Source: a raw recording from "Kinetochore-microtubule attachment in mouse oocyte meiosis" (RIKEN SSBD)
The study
The authors film live mouse oocytes and ask how the stability of kinetochore-microtubule attachments is regulated over meiosis I, looking at Aurora B/C kinase, the phosphatase PP2A-B56 and chromosome stretching.

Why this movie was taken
It is one recording of a set comparing oocytes that express mNeonGreen-Nsl1, PP2A-B56ε-mNeonGreen or PP2A-B56ε-mNeonGreen-Nsl1 (Nsl1 is a kinetochore protein, so the last fusion presumably targets the phosphatase subunit there). Which one this oocyte had is not recorded. Left panel: fluorescence, maximum projection of 17 confocal planes 1.5 µm apart; green is the fusion, magenta is H2B-mCherry (chromosomes). Right panel: transmitted light, middle plane only. Field 30 µm, 0.068 µm per pixel; 60 frames about 15.1 min apart, 0 to 891.4 min. The stage at the first frame is not recorded. One frame is missing (black). Contrast is fixed per channel for this movie alone, bleaching is uncorrected and weak green may be background. Depth is lost in the projection; whole-field jumps are probably re-centring. The recording was not chosen for what it shows and may be uneventful.

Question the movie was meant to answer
Where is the green fusion over time, and how do the chromosomes behave in an oocyte expressing it?

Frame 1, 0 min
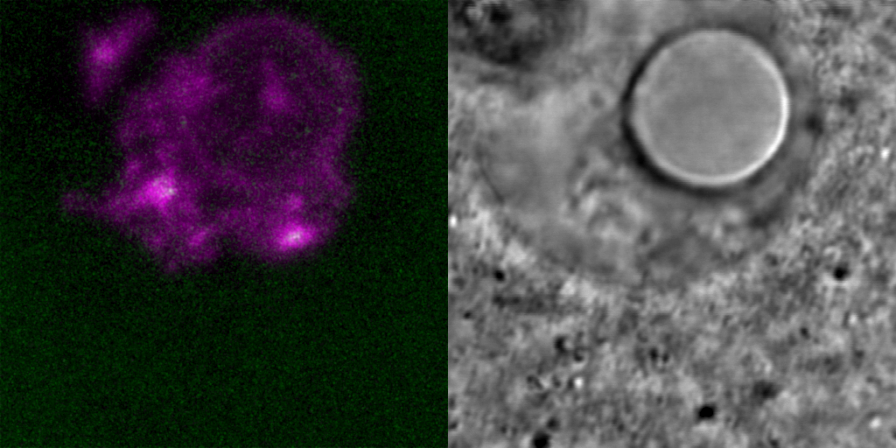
This mouse oocyte is still in prophase I arrest, its chromosomes enclosed in a germinal vesicle. Transmitted light shows the smooth nuclear area set off from granular cytoplasm, with a compact nucleolus about 10 µm across. H2B-mCherry marks decondensed chromatin that spreads through part of the nucleus, outlines the nucleolus and brightens into a few clumps, probably clustered pericentromeric heterochromatin. The partial rim suggests a surrounded-nucleolus configuration, which in other work goes with competence to resume meiosis.

On resumption, Cdk1 activation normally dissolves the envelope, the chromosomes condense into 20 bivalents, and a spindle assembles without centrosomes. Kinetochores then make attachments that are often wrong at first. Aurora B/C phosphorylation destabilises them, while PP2A-B56 opposes it and lets correct attachments, stretched under tension, persist until anaphase I. If the fusion here is the Nsl1-targeted B56ε, it tests whether extra phosphatase at kinetochores changes that balance; the other two would serve as comparisons.

The mNeonGreen fusion is weak. The faint haze is slightly stronger in the cytoplasm than in the nucleus, though it may be partly background. Small pale points within the brightest chromatin clumps could be fusion at clustered centromeres, but crosstalk from intense H2B is also possible. No spindle or individual bivalents are present yet.

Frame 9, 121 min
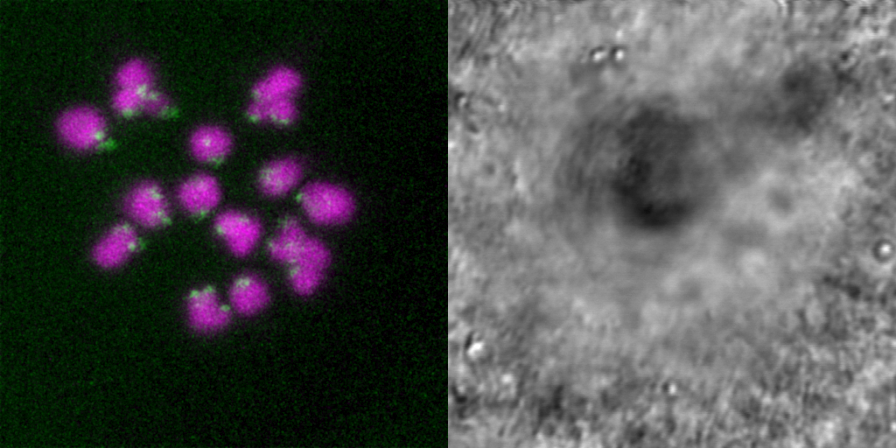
The oocyte has resumed meiosis and is in early prometaphase I. Between 15 and 30 min the germinal vesicle and nucleolus disappeared and the chromatin collapsed into one compact mass roughly 9 µm across, which was still closed at 45 min. This mass loosened by 60 min, then opened into separate bodies scattered over about 20 µm. There are fewer distinct bodies than the 20 bivalents expected, probably because some overlap in projection.

The fusion now forms discrete puncta, often several per bivalent and at or beyond the H2B edge, so it is probably at kinetochores. Some were already visible at 15 min, which makes crosstalk a poorer explanation for the points in the first frame. This location does not identify the fusion, since B56 itself can be recruited there.

On peripheral bivalents most puncta face the group's centre, with the arms outward. In other mouse oocytes, chromosomes spread over the surface of a microtubule ball at this stage; a similar ball, unlabelled here, probably occupies the granule-poor zone. There is no metaphase plate or clear bivalent stretching yet, so stable bipolar attachment is not evident.

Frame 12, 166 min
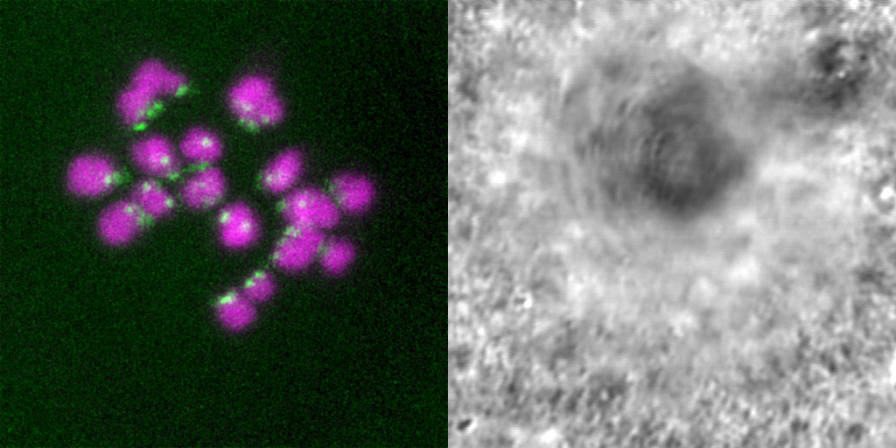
The oocyte stays in prometaphase I, with its bivalents rearranging but not yet aligning. The outer bivalents largely hold their positions, while inner ones move several micrometres between frames. Around 136–151 min many fall into a loose, incomplete arc, but by 166 min several have regrouped on one side of the centre. In other mouse oocytes, bivalents gather into a belt around the forming spindle; this arc may be a passing view of something similar, though projection and tilt could also produce it.

The fusion remains in puncta, and most outer bivalents still carry theirs on the inward face. On several, two or more puncta share that face rather than sitting at opposite ends, so homologous kinetochores are probably not yet pulled to opposite poles. By 166 min some puncta are brighter and elongated beyond the H2B edge, perhaps from pulling along microtubules or simply from kinetochores overlapping. These few do not establish a general rise in fusion recruitment. Transmitted light still resolves no bipolar spindle.

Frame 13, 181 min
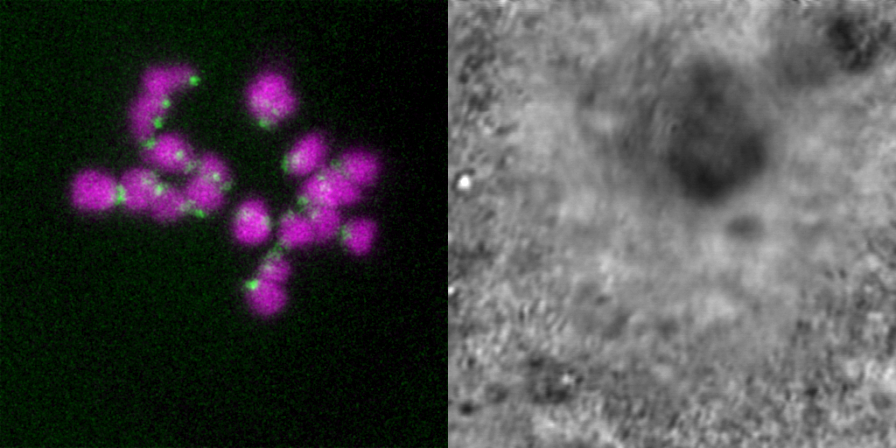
The oocyte is still in prometaphase I, and its bivalents are now gathering into two loose clusters on opposite sides of a chromosome-poor centre. Several bivalents on one side moved about 2 µm together, while the outermost on the other side shifted only about 1 µm. Neighbours within each cluster closed up, overlapping in projection. Bivalents carried along a shared, still-reorganising microtubule array would probably move this way, although some cell drift or rotation could contribute. No single plate has formed, so these clusters need not be two spindle sides.

The fusion remains at the presumed kinetochores. Several puncta that were drawn out at 166 min are now compact and round, so that elongation was brief and gives little evidence of sustained pulling; short-lived attachments or a changed viewing angle could explain it. Many puncta still face inward, including those lining the curved outer group, and few bivalents show kinetochores clearly at opposite ends. Stable biorientation therefore still appears uncommon.

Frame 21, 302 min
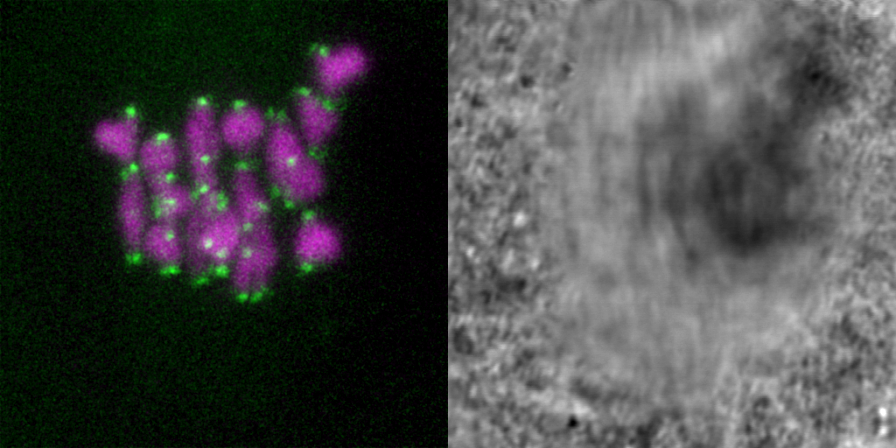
The oocyte has formed a bipolar spindle, and most bivalents are now bioriented and gathering toward its middle, late in prometaphase I. Transmitted light shows a fibrous, granule-poor spindle, with fibres parallel to the long axes of stretched bivalents.

A few bivalents were already elongated between opposite-end puncta at 212 min, though still few at 227 min. By 242–257 min many were, while scattered over about 25 µm along the spindle. Between 287 and 302 min most drew into a broad band about 13 µm deep, so stretching came before alignment. Homologous kinetochores are probably pulled poleward while chiasmata hold them together. One edge bivalent now spans about 6 µm between its end puncta.

A few peripheral bivalents remain rounder, and one lies beyond the band with visible puncta clustered at one corner, so it may lack a bipolar attachment. The kinetochores also gain fusion: the signal on the chromosomes rises about 1.7-fold between 196 and 302 min, and the brightest puncta by about 30%, while H2B and the cytoplasmic haze stay roughly level. Continued expression could supply this, or stronger recruitment; if the fusion carries B56, a gain would fit the PP2A timer of attachment stabilisation proposed for mouse oocytes [PMC7072534].

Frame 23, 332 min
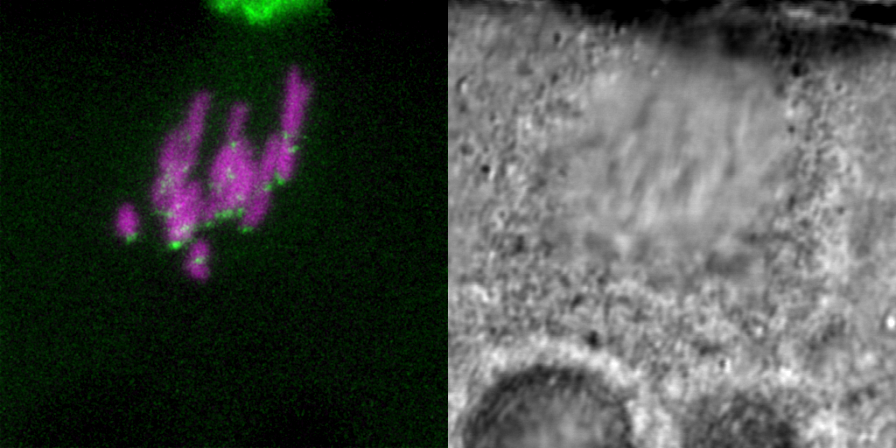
By 332 min the oocyte has entered anaphase I. At 317 min it had bioriented one more bivalent: the outlier whose puncta had clustered at one corner was elongated beside the main group, with puncta about 7 µm apart at opposite ends. The other bivalents packed closer sideways, but their band was still about 15 µm deep, so the oocyte entered anaphase from a loose alignment, unless separation had just begun.

One homologue set is now in view, with about half the chromosome area and some 60% of the H2B seen before. Its puncta lead inward while long arms trail toward the cell edge; the partner set is out of view. Although the field has jumped, the oocyte carried one larger and one smaller vacuole-like body before and after, so this is most likely the same cell.

The fusion has changed place. A very bright band at least 8 µm wide, free of H2B, lies at the cell edge beyond the trailing arms, and kinetochore puncta are about a quarter dimmer. This is probably the central spindle being squeezed into a midbody: in two other oocytes of this set the fusion gathers in just such a band between the separating chromosome sets. PP2A-B56 acts at the anaphase central spindle in other cells (work cited in PMC6398977). Anaphase comes about 5 h after envelope breakdown, slightly ahead of the roughly 5.3–6.3 h of the three other recordings.

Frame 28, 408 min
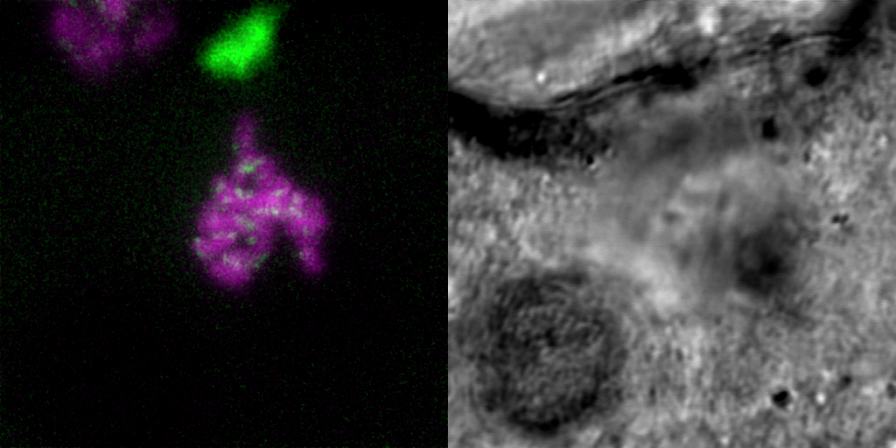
The oocyte has completed anaphase I and probably extruded a polar body, and is now entering prometaphase II. At 347 min the retained set moved inward and bunched up, while one chromosome trailed a thin arm about 9 µm long toward the cortex. By 363 min this arm had joined a compact mass about 8 µm across. A second, dimmer chromatin mass, seen from 378 min, lies across the dark cell boundary by 408 min, so it is most likely the polar-body set.

The bright H2B-free fusion structure narrows from its broad 332-min band to about 4 µm by 347 min, and by 408 min stands at the boundary between the two chromosome sets. This is where a midbody should be; in other mouse oocytes, markers pass from the anaphase midzone to a meiotic midbody between egg and polar body [PMC10654508].

The retained chromosomes loosened by 408 min without a visible nucleus re-forming, consistent with direct passage into meiosis II. Their puncta faded to about a quarter of the 317-min contrast by 378 min, then sharpened again. Packing contributes, but another oocyte of this set loses its puncta at the same stage, so the fusion probably leaves kinetochores in part as it gathers at the midzone.

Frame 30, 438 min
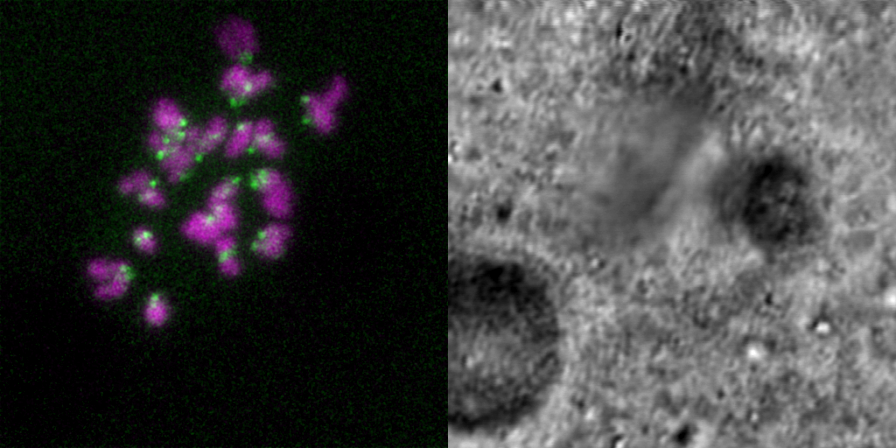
The oocyte is now clearly in prometaphase, most likely of meiosis II. Its chromosomes have broken out of the compact mass into individual bodies, spreading from about 9 by 12 µm at 408 min to about 15 µm across by 423 min and 18 by 21 µm by 438 min. An unlabelled microtubule array growing among them probably pushes them outward, since a smooth, granule-poor zone occupies their centre.

Many bodies carry two close puncta, as expected for dyads whose sister kinetochores are now distinct. On the outer ones these mostly face inward, with the arms outward, recalling early prometaphase I. Since the paired puncta share a face, those sisters are probably not yet pulled to opposite poles. A few small bodies might be single chromatids or dyads seen end-on.

The fusion is returning to kinetochores: the signal on the chromosomes doubles between 408 and 438 min while H2B rises by only about a fifth, so reloading probably adds to the effect of unpacking. The presumed polar-body set and midbody are out of view by 438 min, partly through re-centring.

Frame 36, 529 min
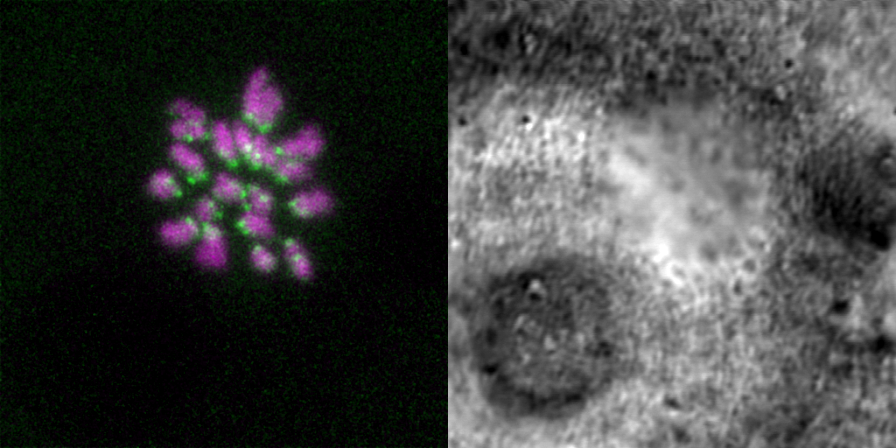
The oocyte has gathered its chromosomes into a compact, evenly spaced rosette, probably a metaphase II plate, or one nearly formed, seen along the spindle axis. The chromosomes were still scattered over about 18 by 20 µm at 453 min, with a chromosome-poor centre. By 483 min outliers had moved in and the centre had filled, shrinking the group to about 14 µm across. It then changed little while neighbours kept shifting. Kinetochore-driven congression along a spindle that is becoming bipolar would explain this, and the rounded granule-poor zone around them could be that spindle end-on.

Roughly 18–20 bodies are now resolved, close to the 20 dyads expected. Outer dyads still point their arms outward and their fusion puncta inward, as a polar view would show. Poleward sister stretching would then lie in depth, so biorientation is unproven, and chromosomes on a smaller microtubule ball remain possible.

The fusion keeps its kinetochore puncta but also builds up along the chromosomes. The median signal over chromatin nearly doubles between 438 and 529 min, while H2B rises little and the haze hardly at all. The H2B-free body that reappears at 483–499 min is probably the midbody remnant.

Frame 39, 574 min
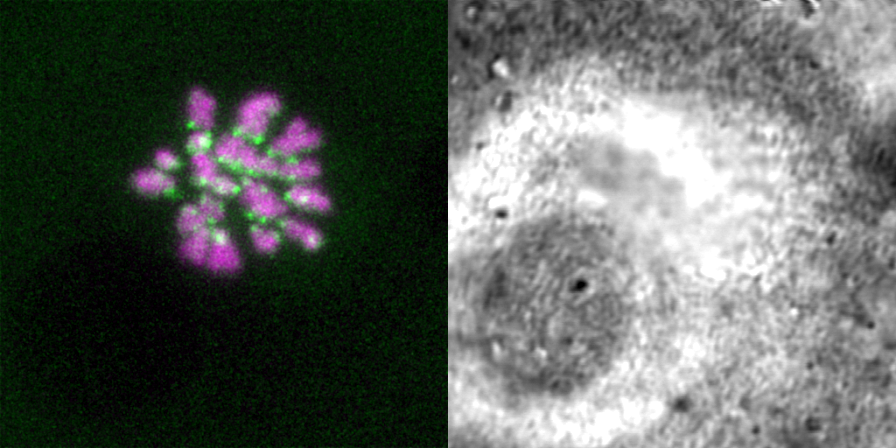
The oocyte is holding its compact chromosome rosette while individual dyads keep moving within it. At 544 min one dyad lay about 2 µm outside the group, arm outward and fusion puncta inward. By 559 min a dyad in that region, probably the same one, was closer again, and by 574 min no clear outlier remained. A brief loss or change of attachment followed by recapture would explain this, as would outward pushing on its arm or a shift in viewing angle.

Some inner dyads draw together into a short row by 574 min, but overall the group stays about 13 µm across. About 90 min in this form without segregation fits metaphase II, where unfertilised mouse eggs normally arrest, although arrest and biorientation are still unproven.

The fusion still marks kinetochores but goes on building up along the chromosomes, where its signal was already higher at 559 min than at 529 min. The stronger diffuse haze at 574 min accompanies brighter transmitted light, so it is weak evidence for more fusion in the cytoplasm; the haze is low over the vacuole-like body.

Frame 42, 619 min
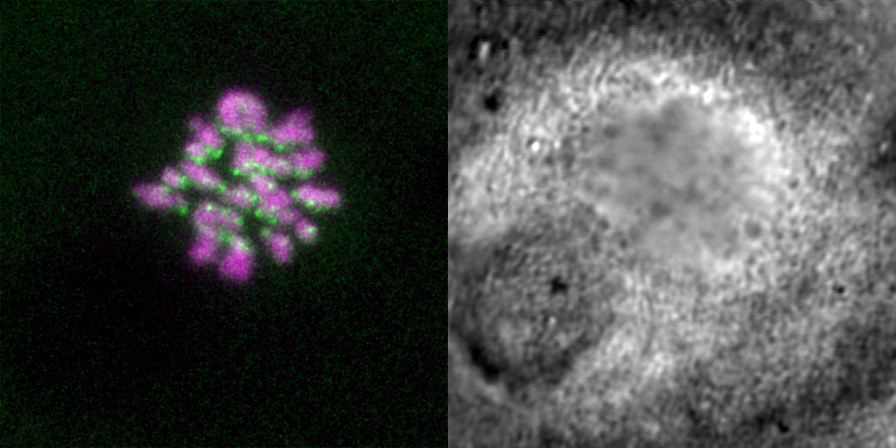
The oocyte is still holding its chromosome rosette, now about 13–14 µm across and unsegregated for more than two hours, which strengthens the case for metaphase II arrest. In other unfertilised mouse eggs, Emi2 maintains this state by restraining the APC/C; that is inferred here, not seen.

Dyads turn and flex in place more than they change position. The gap beside the chromosome at one edge narrows by 589 min, while that chromosome goes from a bent rod to an arch and then a nearly closed ring by 619 min. Its arms probably curve outward as its kinetochores stay anchored inward, though rotation in projection could contribute.

Transmitted light now clearly shows a rounded, granule-poor zone of similar width around the rosette. This supports a spindle seen nearly end-on, but does not exclude a microtubule ball or prove biorientation. The extra haze at 574 min fades with the transmitted light, whereas the fusion on the chromosomes stays at its raised level and edges up. The chromosomes, not the cytoplasm, are therefore accumulating it, over their arms as well as at kinetochore puncta.

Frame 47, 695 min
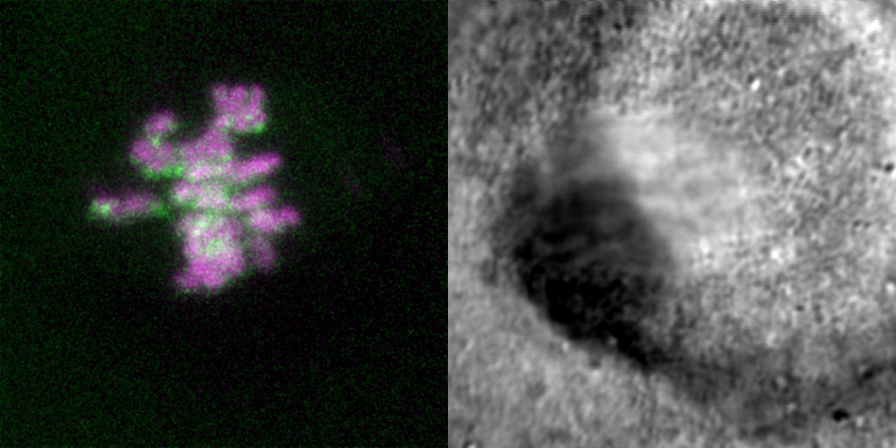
The oocyte still has not segregated its chromosomes, but its spindle is probably tilting toward a side view as its chromosome group loses the rosette form. The group stays rounded at 635 min. By 650 min gaps open at its edge and several chromosomes lie as parallel rods, and by 695 min they form an irregular band about 14 µm long, with one outlier. The granule-poor zone becomes fibrous and lies against a dark rounded body at the cell edge, perhaps through spindle movement or whole-cell rotation.

The outlier, a rod protruding since 650 min, is drawn out toward that edge, with fusion at its far tip and near its inner end, about 4–5 µm apart. It resembles a stretched meiosis I bivalent, but a polar body has already formed, so it is more likely a dyad under tension or two overlapping dyads.

The fusion stands out less as kinetochore puncta and more as a signal along whole chromosomes. By 695 min punctum contrast has dropped by over a third since 619 min, while the overall chromosomal signal is maintained. This is redistribution or added arm signal rather than unloading, although tilt and focus also soften the puncta. No two separating sets are visible.

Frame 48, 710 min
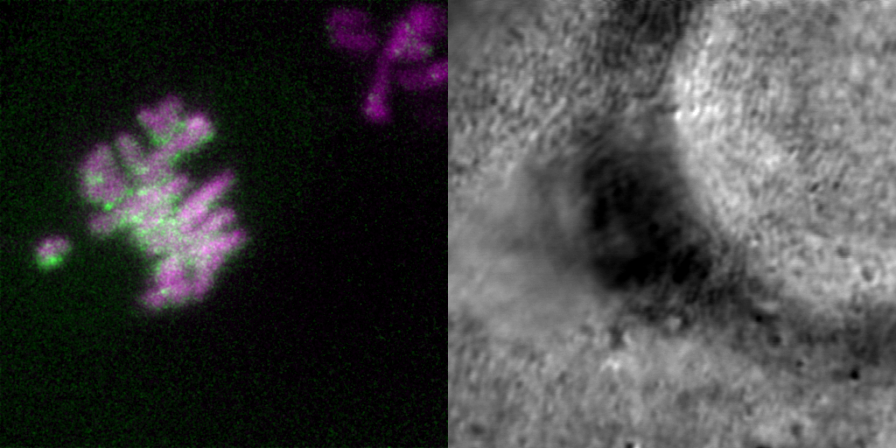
The oocyte is most likely in metaphase II, with one chromosome off the plate. A second set of H2B-labelled chromosomes has come into view inside a large rounded, granular body beside the oocyte, probably the first polar body, although a neighbouring oocyte is not ruled out. Its chromosomes are condensed and long-armed, and carry the fusion only as small faint puncta, with arms at background. The oocyte's own chromosomes carry it along their whole length, so that arm signal is unlikely to be crosstalk from H2B; it appears to depend on the egg's cytoplasm, although greater depth may dim the polar-body set.

The main group still forms one irregular band about 14 µm long, with parallel rods across part of it and fusion strongest along its inner part, so sister sets are not separating.

The probable 695-min outlier is now a compact body about 2 µm across, some 2 µm clear of the group, with bright fusion on its far face. Its stretched connection may have broken, leaving a single chromatid, or the dyad may have lost its inward attachment and recoiled toward a pole; earlier overlap is also possible.

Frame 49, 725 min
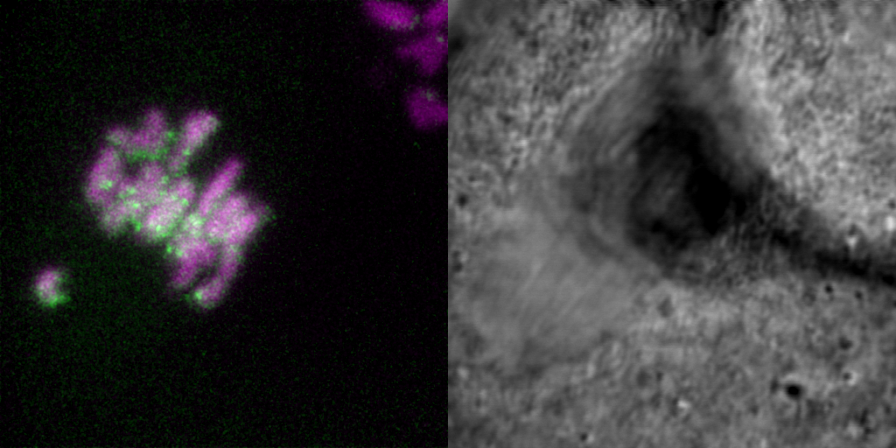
The oocyte still holds its metaphase II-like chromosome band, but its lone chromosome has moved further toward one end of the spindle. The band remains about 14 µm long, with no sister sets separating. Its parallel rods now match faint fibres in the granule-poor zone beside them, which supports a spindle lying nearly side-on and crossing the band.

The off-plate chromosome sits inside that zone, with its gap to the band widening from about 2 to 4 µm. Its fusion still lies mainly on the side away from the band, as if a kinetochore attached to one pole leads it poleward. Its persistence makes simple overlap or a momentary excursion less likely, but whether it is a dyad or a single chromatid remains unresolved.

Within the band, fusion puncta look sharper, probably because of focus or reorientation rather than loading. Many lie toward the lone chromosome's side, so opposite-facing sister kinetochores are not clear for most dyads. The presumed polar-body chromosomes shift partly out of view, still condensed.

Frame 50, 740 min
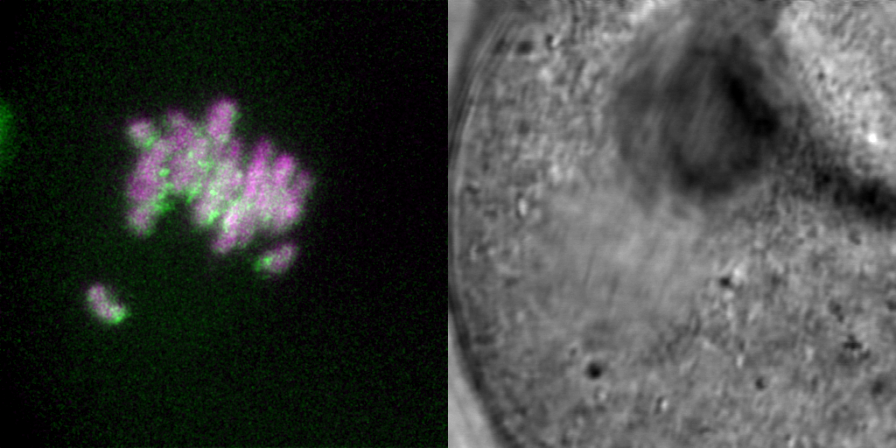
The oocyte keeps its metaphase II-like band, but its alignment is slightly looser, with a second chromosome now sitting just off the plate. This one lies about 1 µm beyond one end of the band, probably the rod that protruded there at 725 min. The first stray is about 1 µm farther from the band's centre, although its gap to the nearest chromosome barely changes. It now appears as a short rod about 3 µm long, either because it turned or because it is viewed from a new angle.

Both strays carry fusion on the end facing the spindle's midline on that side, where faint fibres run through the granule-poor zone. Their kinetochores probably attach mainly to the same pole, though no pole is visible. Neither shows clear fusion at its opposite end, so dyad or single chromatid remains open.

Most chromosomes stay together without sister sets separating, so this is not anaphase II. An H2B-free fluorescent body now appears at the oocyte's edge. It could be the midbody remnant, which would lie outside the oocyte, but it is on the far side from the polar body, so its identity is uncertain.

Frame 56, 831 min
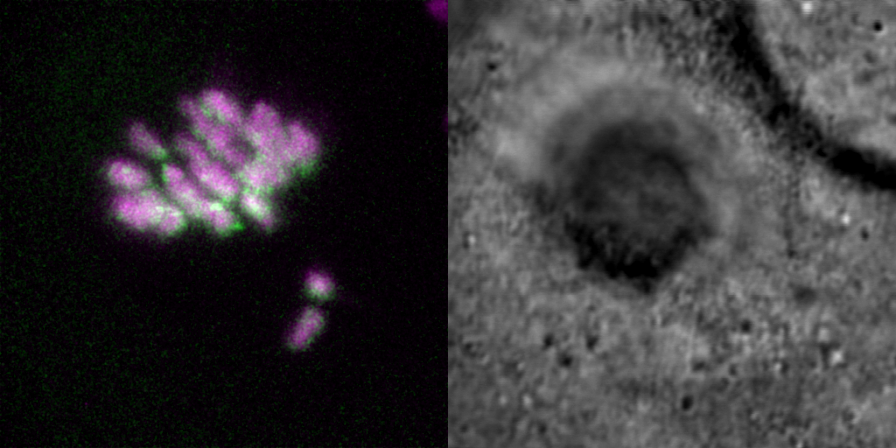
The oocyte is losing metaphase alignment further: the second off-plate chromosome has left the band, and both strays are converging, probably on the same spindle pole. The second stray's gap to the band widens from about 1 µm to 5 µm by 786 min, then changes little. The strays meanwhile close from about 12 µm to 3 µm apart, steadily enough to resemble poleward travel on one shared microtubule array. The first turns as it moves, so its fusion-marked end keeps facing roughly toward the other, as expected if its kinetochore leads. The dark rounded body drifts across the chromosomes and the fibrous zone is lost from view, so spindle or cell rotation may account for part of the convergence.

Most chromosomes remain in one group about 14 µm long, opening from 801 min into parallel rods without forming two clear sister sets. Two unbalanced strays fit failed biorientation or cohesion loss better than anaphase II. The fusion covers whole chromosomes, with few distinct puncta. It peaks at 771 min and by 831 min is back near its 740-min level; the haze darkens together with the transmitted light, so this is not evidence that the chromosomes lost fusion.

